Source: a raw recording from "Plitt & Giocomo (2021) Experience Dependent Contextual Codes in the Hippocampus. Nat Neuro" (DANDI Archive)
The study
Head-fixed mice run along virtual linear tracks whose appearance can be blended between two extremes (morph 0 and 1) while hippocampal CA1 is imaged by two-photon microscopy through an implanted cannula. The authors ask how prior experience shapes how CA1 represents position and context.

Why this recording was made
It is one of many sessions, not chosen for what it shows. Awake male mouse R1 (CaMKII-cre) is in the rare morph group, trained largely on the extremes. GCaMP6f in excitatory neurons brightens as calcium rises when they fire. Left: fluorescence. Right: same field, rise above each pixel's clip median divided by local noise; bright spots are active cells, fine speckle is noise. Clip 0 to 44.95 s, 140 frames about 0.32 s apart, each averaging 5 raw frames, aligned, binned and smoothed over neighbouring frames, so fast events are blurred. Scale not recorded. Lap 49 (morph 0) 2.8-16.7 s; lap 50 (morph 0.25) 18.3-27.0 s; lap 51 (morph 0) from 38.4 s past the end. Rewards 10.3 s (305 cm) and 43.8 s (252 cm); licking 9.0-13.5 and 42.9-44.9 s. The mouse is slow or stopped about 8-14 s and from 42 s, otherwise running, also between laps.

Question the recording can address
Which cells become active, when and where in the field, and does this relate to laps, position, running or reward?

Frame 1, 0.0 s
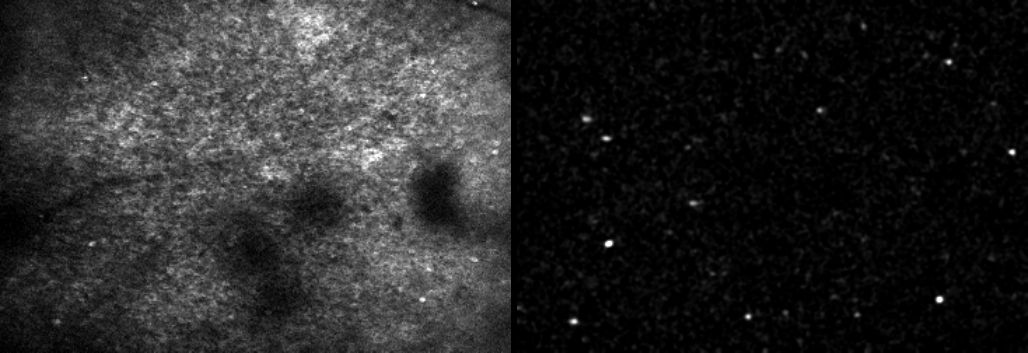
These are excitatory neurons of hippocampal CA1, mostly pyramidal cells packed into a thin sheet and seen through the cannula. Each receives input from CA3 and entorhinal cortex, and a burst of spikes lets calcium into the cell body, where GCaMP6f binds it and brightens within a fraction of a second, then fades more slowly. In other work, many of these cells act as place cells, firing in a restricted stretch of track, and the set can change when the context changes; running, reward and stopping also shape who fires. Here, laps at morph 0 and 0.25 let us ask whether the same cells return at the same positions, and what happens around reward.

At present the mouse is running between laps, before lap 49, and the network is sparsely active: about ten cells stand well above their own baseline, scattered rather than clustered, while most of the sheet, including nearly all of the enlarged region, stays near noise. The dense, grainy glow is resting fluorescence from packed cells and their processes; the dark patches are probably vessels blocking light. Because these cells are active before the lap begins, their firing cannot yet be assigned to a track position, and one frame cannot show whether they are starting or fading.

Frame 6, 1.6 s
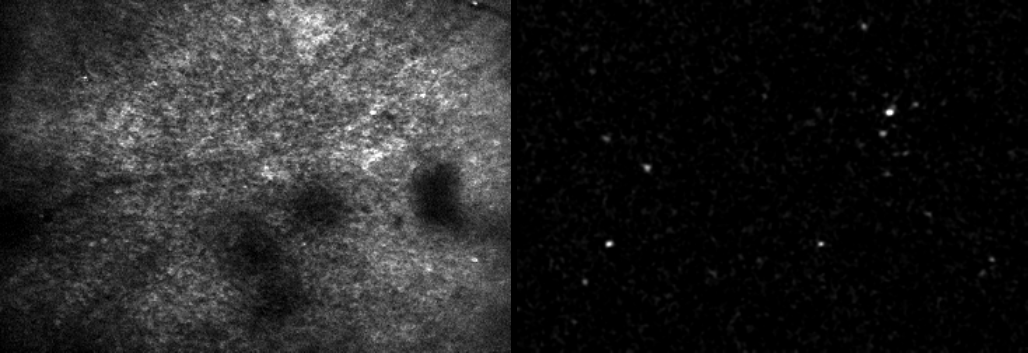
The active set turns over almost completely within 1.6 s, while the mouse is still running between laps. Most cells lit at the start were near the end of a transient. The strong cell near the lower right edge stays bright to 0.6 s, is faint at 1.0 s and is gone by 1.3 s, as expected when spiking stops, calcium is pumped out and GCaMP6f releases it. One cell on the left stays bright throughout, so it probably kept firing or had a larger burst.

New cells take over above the large dark patch. One is active at 1.0-1.3 s and fading by 1.6 s, while its neighbour appears at 1.3 s and is now the brightest cell, visible even in the raw fluorescence. Two others, further left and below, are also rising. This staggered recruitment suggests brief, successive firing rather than one synchronous burst. With no lap under way, it could follow running, elapsed time or the visual scene. The closeness of the new cells may be chance, since CA1 place cells show little mapping of position onto anatomy in other work.

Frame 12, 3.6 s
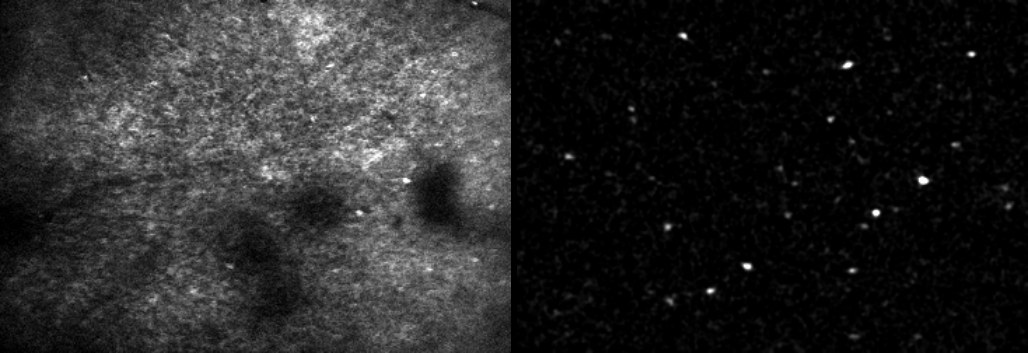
CA1 changes over to a larger active set as lap 49 begins at 2.8 s. Just before, at 2.6 s, only a few cells are strongly active: the cell above the large dark patch, one on the left, and a pair near the lower right edge. By 3.6 s all of these have faded, and about a dozen others, spread across the sheet, are clearly active. The two strongest, just left of that patch, emerge at 2.9 s and are bright by 3.2 s.

Recruitment is staggered. One upper-left cell peaks near 3.2 s and is already weakening, while others along the top and below the patches are still rising at 3.6 s. This fits successive place fields near the track's start, probably driven by entorhinal and CA3 input as the scene changes. A response to the lap's onset itself is also possible, and temporal smoothing blurs exact onsets. Running alone is a weaker explanation, since the mouse was already running. Seeing the same cells at the starts of laps 50 and 51 would show whether the response repeats.

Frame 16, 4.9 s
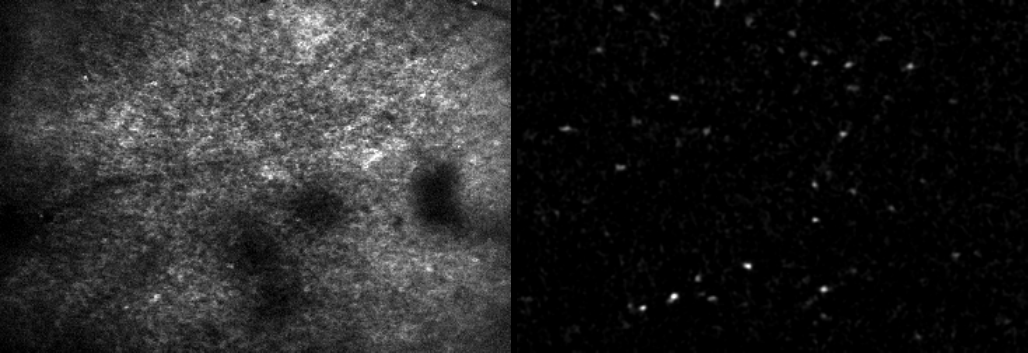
CA1 passes activity from the cells that fired at the lap's start to a new set as the mouse runs on through lap 49. The two strongest early cells, left of the large dark patch, switch off in turn: the lower one dims by 3.9 s and is gone by 4.2 s, while its neighbour stays bright to 4.2 s and is near baseline at 4.9 s. Such fading is expected once spiking stops and calcium is cleared.

Others overlap with them. A cell near the top peaks around 3.9-4.2 s and then weakens. A lower cell, or tight pair, brightens from 3.6 to 4.2 s, followed by a neighbour to its left and a cell further right, both clearer by 4.9 s. One cell below the patches stays active throughout, probably from a wider field or longer burst.

Recruitment continuing two seconds into the lap makes a single onset response insufficient and favours successive place fields, although elapsed time would give the same order within one lap.

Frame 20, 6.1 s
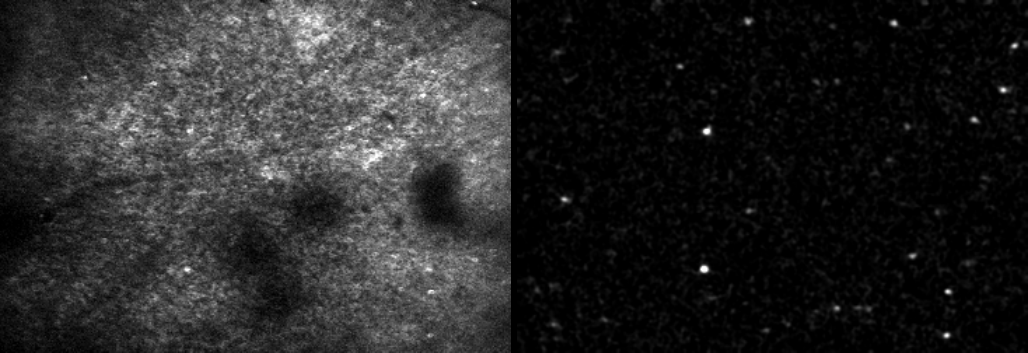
CA1 hands activity on again as the mouse keeps running, about three seconds into lap 49 and well before reward. The cells that dominated at 4.9 s drop out in sequence: the lower pair is gone by 5.5 s, and its neighbour to the left and the cell beside the lower dark patch are near noise by 5.8 s. Some cells are active only in between, including a few near the middle dark patch that peak around 5.2-5.5 s.

Two strong cells on the left differ in timing. The upper one rises by 5.2 s and stays bright to 6.1 s, probably from sustained firing; the lower one appears only at 5.8 s and is still brightening, with both visible in raw fluorescence. Several cells toward the right side also join at 5.8-6.1 s.

The ongoing relay, with the start-of-lap cells still quiet, fits successive place fields of different widths. Elapsed time remains an alternative, and the right-sided grouping may be chance.

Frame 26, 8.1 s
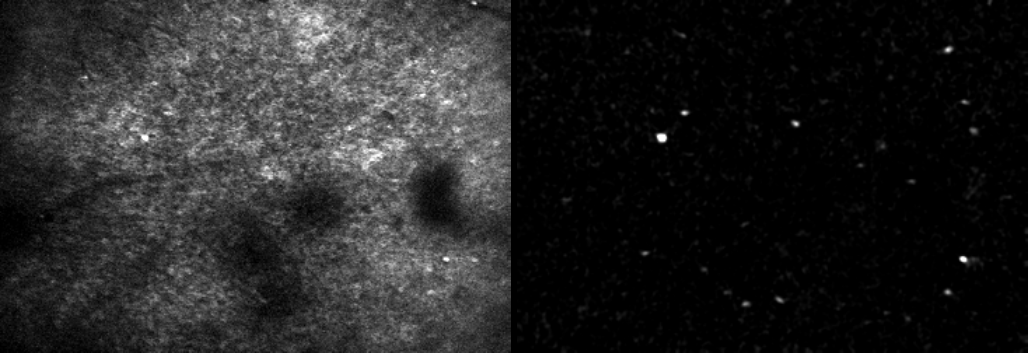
CA1 completes another handover as the mouse nears the end of its run and starts to slow. The two cells that dominated the left at 6.1 s switch off in the order they came on. The upper one dims by 7.1 s and is near baseline by 7.8 s; the lower one is strongest around 6.5-7.1 s and almost gone by 8.1 s. That similar delay suggests neighbouring, overlapping fields rather than a shared stop signal.

Two cells bridge the gap, one at the lower left and one between the middle and large dark patches. Both appear by 7.1 s, peak near 7.4 s and fade. A new upper-left cell then emerges at 7.8 s and becomes the brightest by 8.1 s, also in raw fluorescence, while a lower-right cell and several weaker ones join.

These latest cells could encode this stretch of track, deceleration or reward approach. They precede licking and reward, so neither consumption nor delivery explains their onset.

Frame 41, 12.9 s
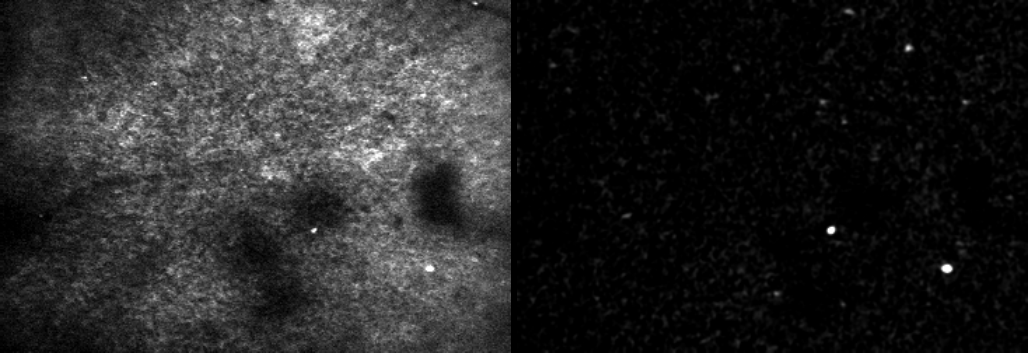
CA1 goes from a relay of brief transients to sustained firing in two cells as the mouse stops, licks and is rewarded. The approach cells drop out first: the upper-left cell and the lower-right one are near baseline by 9.7 s, before reward, so they do not encode stopping or licking as a whole. A cell beside the large dark patch bridges 9.1-10.3 s, and several upper-right cells are bright at 11.3 s; most are weak by 12.3 s, though one flickers back by 12.9 s.

Two cells then dominate. The one just below the middle dark patch is faint at reward (10.3 s), strong by 10.7 s and still bright at 12.9 s. The lower-right one flares at 10.7 s, dips by 11.3 s, then climbs to its strongest at 12.3-12.9 s. Such persistence probably needs continued spiking. Both start within about 0.4 s of reward, so delivery or consumption could drive them, but so could a place field held active by a nearly stationary animal, or immobility itself. The dip while licking continues shows that the lower-right cell does not simply follow consumption. The second reward, at 252 cm rather than 305 cm, will help separate these.

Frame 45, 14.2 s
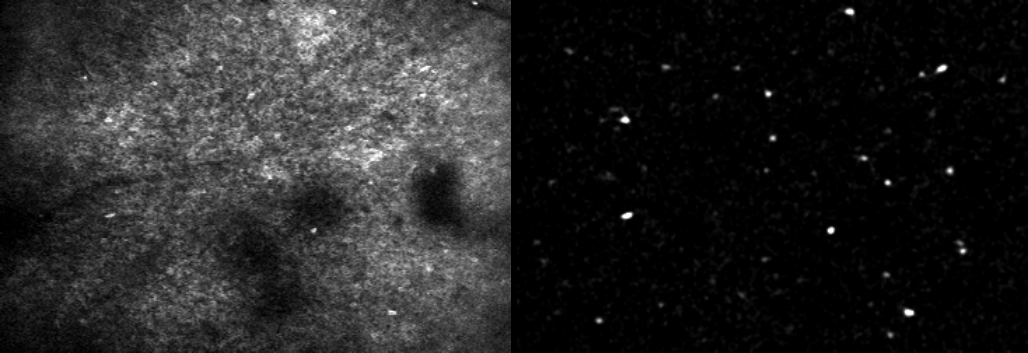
CA1 leaves its quiet, two-cell state and recruits a broad new set as licking ends (13.5 s) and the mouse starts running again at about 14 s. The lower-right cell is fading by 13.3 s, much weaker at 13.6 s and almost gone by 14.2 s, so its spiking probably stopped near the end of licking. The cell below the middle dark patch stays strong to 13.9 s and is only slightly weaker at 14.2 s. Licking alone therefore does not explain its activity; a place field here or the pause itself still could.

New cells join in steps. One between the middle and large patches, one at the top and one near the lower edge are visible by 13.6 s; two on the left strengthen by 13.9-14.2 s, and an upper-right cell is strong only at 14.2 s. This stagger argues against a single synchronous burst. It fits the return of running-related drive and place fields beyond the reward site, although the earliest cells may signal the end of consumption or preparation to move; smoothing blurs that order.

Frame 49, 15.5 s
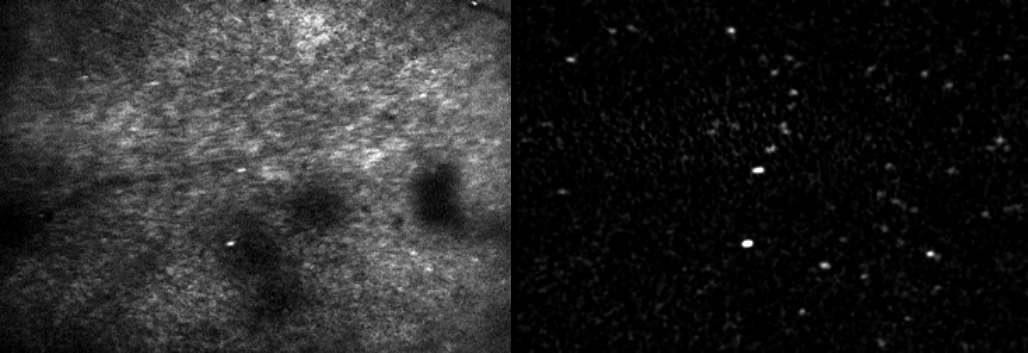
CA1 resumes its fast relay as the mouse runs past the reward site toward the end of lap 49. The cell below the middle dark patch, active since reward, weakens by 14.6 s and is near noise by 14.9 s, soon after running resumes. A place field left behind and a pause signal would both predict this.

The cells recruited around the restart switch off in steps: the upper-right one is fading by 14.9 s and, like the two on the left, almost gone by 15.2 s, and one at the large patch's edge peaks around 14.6-14.9 s and fades by 15.5 s. Two others take over, beside the lower dark patch (strong by 15.2 s) and above the middle one (strong by 15.5 s), probably entering fields late on the track.

Turnover slowed while the mouse stopped and quickened with running, which favours position over elapsed time, though speed also changed. Residual tissue motion streaks the last frames, so faint speckle is not new activity.

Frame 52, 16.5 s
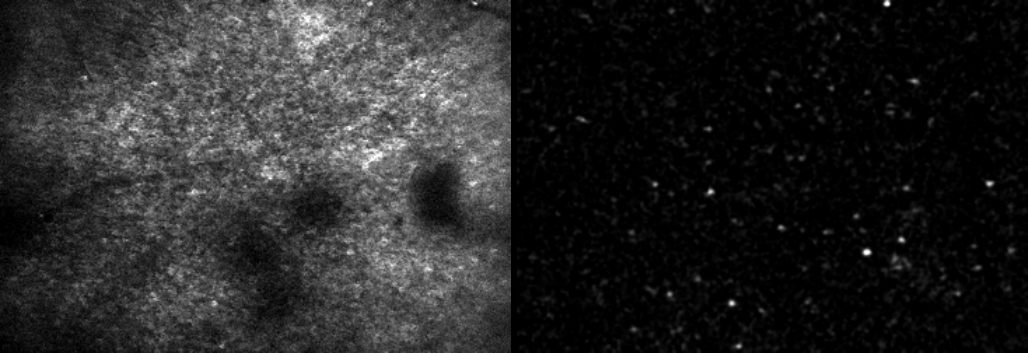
CA1 makes another quick handover as the mouse runs the last stretch of lap 49, which ends at 16.7 s. The two cells that led at 15.5 s, above the middle dark patch and beside the lower one, are still strong at 15.8 s but almost gone by 16.2 s, so they probably fired only briefly. Two others bridge the gap: one just above the upper leader and one right of the lower patch both peak at 15.8 s and have faded by 16.5 s.

A smaller set then appears. One cell below the gap between the middle and large patches is clear by 16.2 s and becomes one of the brightest by 16.5 s; a lower-edge cell strengthens too, while one at the top edge stays bright from 15.8 s.

These cells probably have fields near the track's end, though anticipation of the end is also possible. Whether they stay on after 16.7 s, and return before lap 50 ends, will test this. Tissue motion also settled here, so a slight focus shift could have sharpened the leaders' loss.

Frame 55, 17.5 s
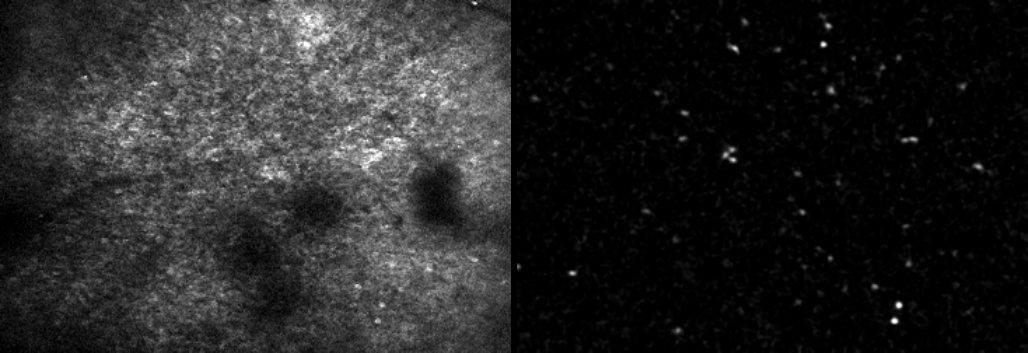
CA1 drops the end-of-track cells and recruits a new set as lap 49 finishes at 16.7 s and the mouse keeps running between laps. The top-edge cell is gone by 16.8 s; the cell below the gap between the patches and the lower-edge one weaken by then and are near noise by 17.1 s. None marks the whole between-lap period, which fits fields at the track's end, though a brief anticipation signal remains possible.

The newcomers start in steps. A left-sided cell peaks near 17.1 s and is already fading, while top cells rise from 16.8 s. Below the large dark patch, the lower of two neighbours appears at 16.8 s and the upper at 17.1 s; both are strong by 17.5 s. A tight cluster above and left of the middle patch also brightens.

Ordered firing thus continues without a lap, probably driven by between-lap scenery, running or elapsed time. The set is largely different from the one before lap 49: the lower-right pair that fired then lies elsewhere, and the left and lower-left cells active at the start of the clip are silent. Being between laps and running is therefore not enough to select a cell.

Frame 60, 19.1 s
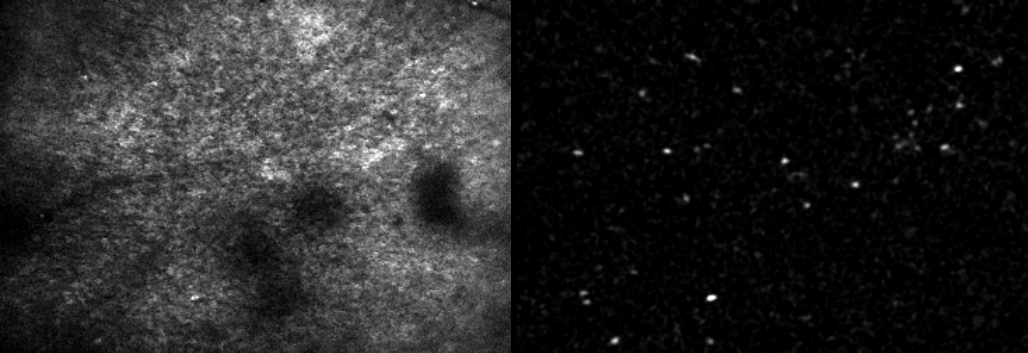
CA1 exchanges its between-lap cells for a new set as lap 50 (morph 0.25) begins at 18.3 s, with the mouse still running. Below the large dark patch, the lower neighbour fades by 17.8 s and the upper after 18.1 s. The tight cluster peaks at 17.8-18.1 s and is gone by 18.8 s; its spots share a time course, so they may not all be separate cells.

Recruitment straddles the lap's start. One cell just above the middle patch peaks at 17.8-18.1 s, and its right-hand neighbour takes over by 18.8 s. Of two cells above the large patch, one peaks at 18.8 s and is already weakening, while the other is brightest at 19.1 s. A lower cell left of the lower patch is strong by 18.8 s and now visible in raw fluorescence.

This order fits successive fields near the start better than one onset response, but the cells are not those of lap 49. None of the strong cells here fired in lap 49's first two seconds, and its leading pair beside the large patch stays near noise. The lower cell fired in lap 49 too, but at 5.2-5.5 s, about 100 cm further along. CA1 therefore seems to be using a different map, as expected if the changed appearance is read as another context; spontaneous switching between maps is also possible.

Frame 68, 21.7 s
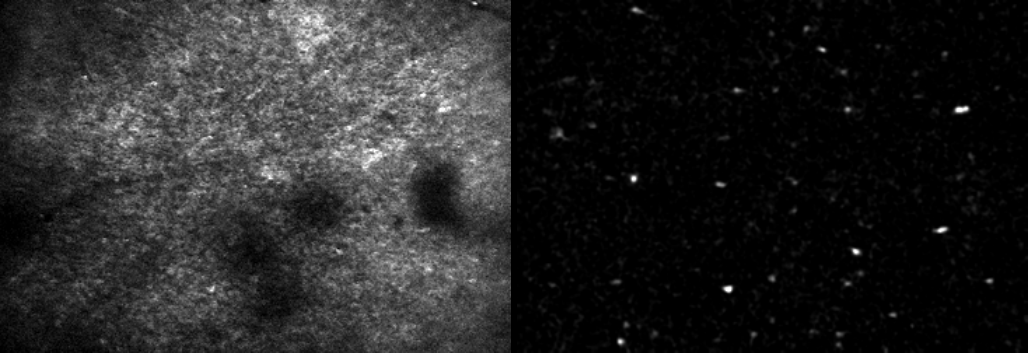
CA1 thins to a few active cells, then recruits a new set, as the mouse runs on to 3.4 s into lap 50. The start-of-lap cells go first: those above the large dark patch are near noise by 20.0 s, and the lower cell left of the lower patch, still strong at 19.4 s, is also gone by then. A cell above and left of the middle patch flares at 19.4-19.7 s and is gone by 20.4 s.

One cell further left then dominates from 20.0 to 20.7 s, fading by 21.3 s. Beside the lower patch, a cell strengthens by 20.7 s and stays bright at 21.7 s. Others join together at 21.3-21.7 s: one on the left, one or two adjoining cells above the large patch, one at its lower edge and one below the gap.

The relay again suggests successive place fields. The lull may reflect sparse fields here rather than lower drive, since running continues. The sequence remains unlike lap 49's: of 35 cells that fired strongly in the first 210 cm of that lap, none is active at matching positions here. The similar look of left- and right-sided activity about 3 s into both laps comes from different cells, so nearly the whole active population has changed, as in global remapping.

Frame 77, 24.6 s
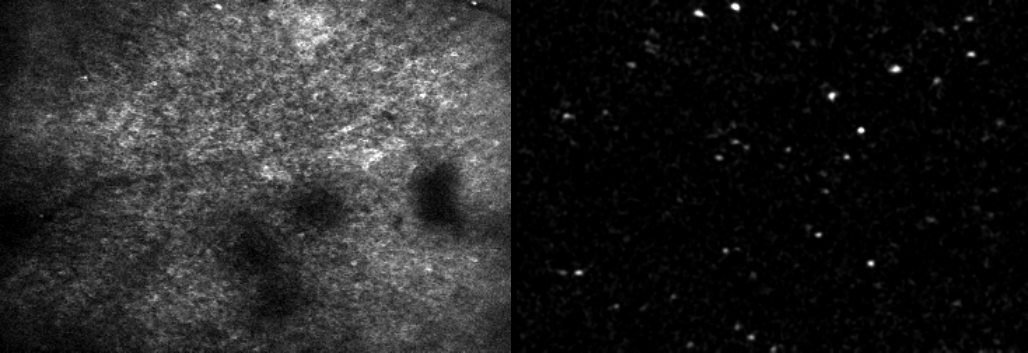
CA1 makes two handovers in under three seconds as the mouse runs to 6.3 s into lap 50. The cells beside and below the large dark patch and at the left are still active at 22.0 s but near baseline by 22.6 s. A smaller set replaces them. One cell below and left of the large patch stays strong from 22.6 to 23.6 s. A cell at the middle patch's upper left flares by 23.3 s, stays bright to 23.9 s and is gone by 24.6 s, when a broader set has appeared toward the top and upper right; one top-edge cell stands out even in raw fluorescence.

A cell just below the middle patch, with a weaker neighbour, is active from 22.6 s and fading by 24.6 s. It lies beside lap 49's long-lasting post-reward cell but is a different one; that cell is silent now, although the mouse runs from about 275 to 330 cm, through the earlier reward site. Its silence means that this place alone does not make it fire; the reward, the stop or lap 49's map could have been required. The relay itself continues to fit successive place fields.

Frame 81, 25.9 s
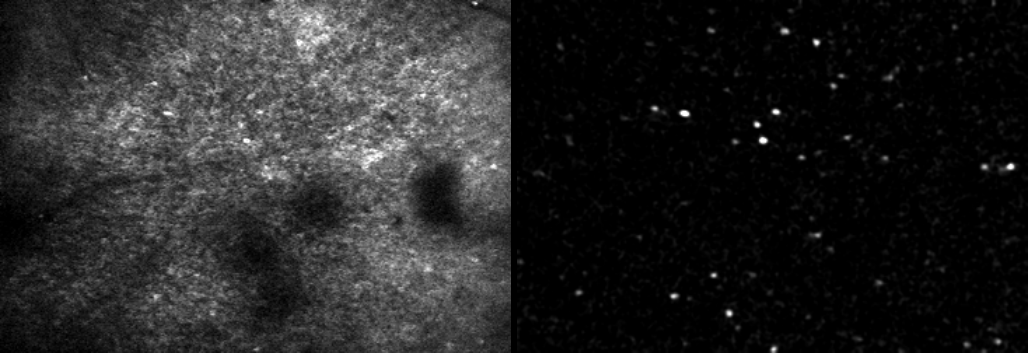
CA1 makes another handover as the mouse runs through the last part of lap 50, now about 1.1 s before its end. The top-edge pair fades by 25.2-25.5 s, and the two upper-right cells that were strong at 24.9 s are near baseline by 25.5-25.9 s. The replacements join in steps: a left-sided cell by 25.2 s, brightening further by 25.5 s, then a tight trio above and left of the middle dark patch, whose lowest member leads at 25.5 s before the other two strengthen by 25.9 s. A cell right of the large patch rises alongside; a bottom-edge cell stays active throughout.

With no stop, lick or reward here, the turnover stays brisk, unlike lap 49's pause. About 1.2 s before lap 49's end, two cells in the same neighbourhood above the middle patch also led, but the trio consists of other cells, and the earlier two are silent now. Late-track fields are therefore not returning in this group, which fits a different map for the blended lap. It also argues against one fixed group of cells signalling that a lap is about to end.

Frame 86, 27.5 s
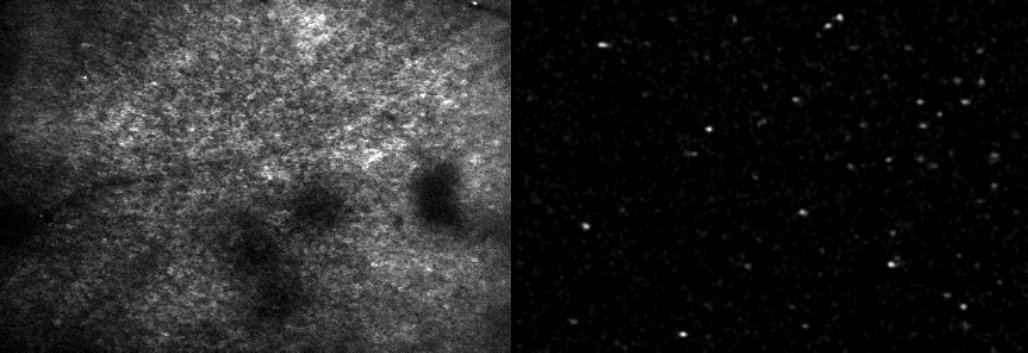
CA1 clears its late-track cells, thins out, and starts a weaker set as lap 50 ends at 27.0 s with the mouse still running. The tight trio switches off member by member: the lowest is faint by 26.5 s, the upper right one peaks at 26.2 s and is weak by 26.8 s, and the middle one lasts to 26.8 s. Their separate time courses suggest three cells with overlapping late fields rather than one shared lap-end signal.

Others fire briefly before the end. One above the large dark patch, one above the gap between patches, and an upper-left cell are strong by 26.5 s and weak by 27.2 s, probably having crossed their fields. The late-lap population barely overlaps with lap 49's: of 37 cells strong in the last two seconds here, only one was active, weakly, in lap 49's last three.

The newcomers are few and dim. A lower-edge cell appears by 27.2 s, and cells at the left, above the trio's left side and below the gap strengthen by 27.5 s. A cell below the gap also fired before lap 49's end, but it was a different neuron, so no lap-end cell is yet seen to repeat.

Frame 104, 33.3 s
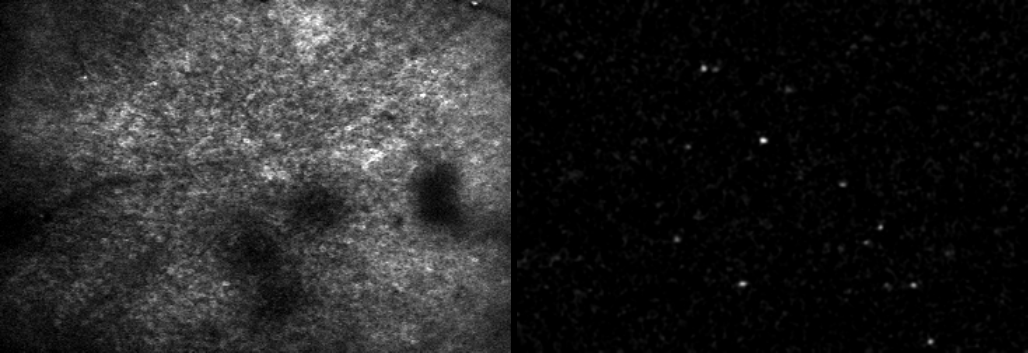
CA1 shifts from brisk relay to a sparser, slower state as the mouse runs through the long gap between laps 50 and 51: about six cells are strong at a time, against about fourteen in lap 50. A tight pair below and left of the large dark patch, and a cell above that patch, flare around 28.1-28.5 s and fade through 29.4 s. Two neighbours below this patch also fired after lap 49, but they are different cells and stay silent here, so that response does not repeat.

A few cells then stay active for longer. Two adjoining upper-left cells are strong by 30.4 s; the left member dims by 31.4 s, but the right lasts to about 33 s, and a cell below them holds from 30.4 to 32.3 s. Another nearby peaks near 31.4 s, and one at the lower patch's left edge is brightest at 32.3 s. One above the middle patch peaks at 32.7-33.0 s and is starting to dim; it is the lowest member of the late-lap trio, so the same neuron takes part both on the track and between laps.

As at the reward stop, persistence probably needs continued spiking, but here the mouse is running, so immobility is not required. Without a lap, changing position cues may be missing, leaving fewer fields to cross; this is a guess.

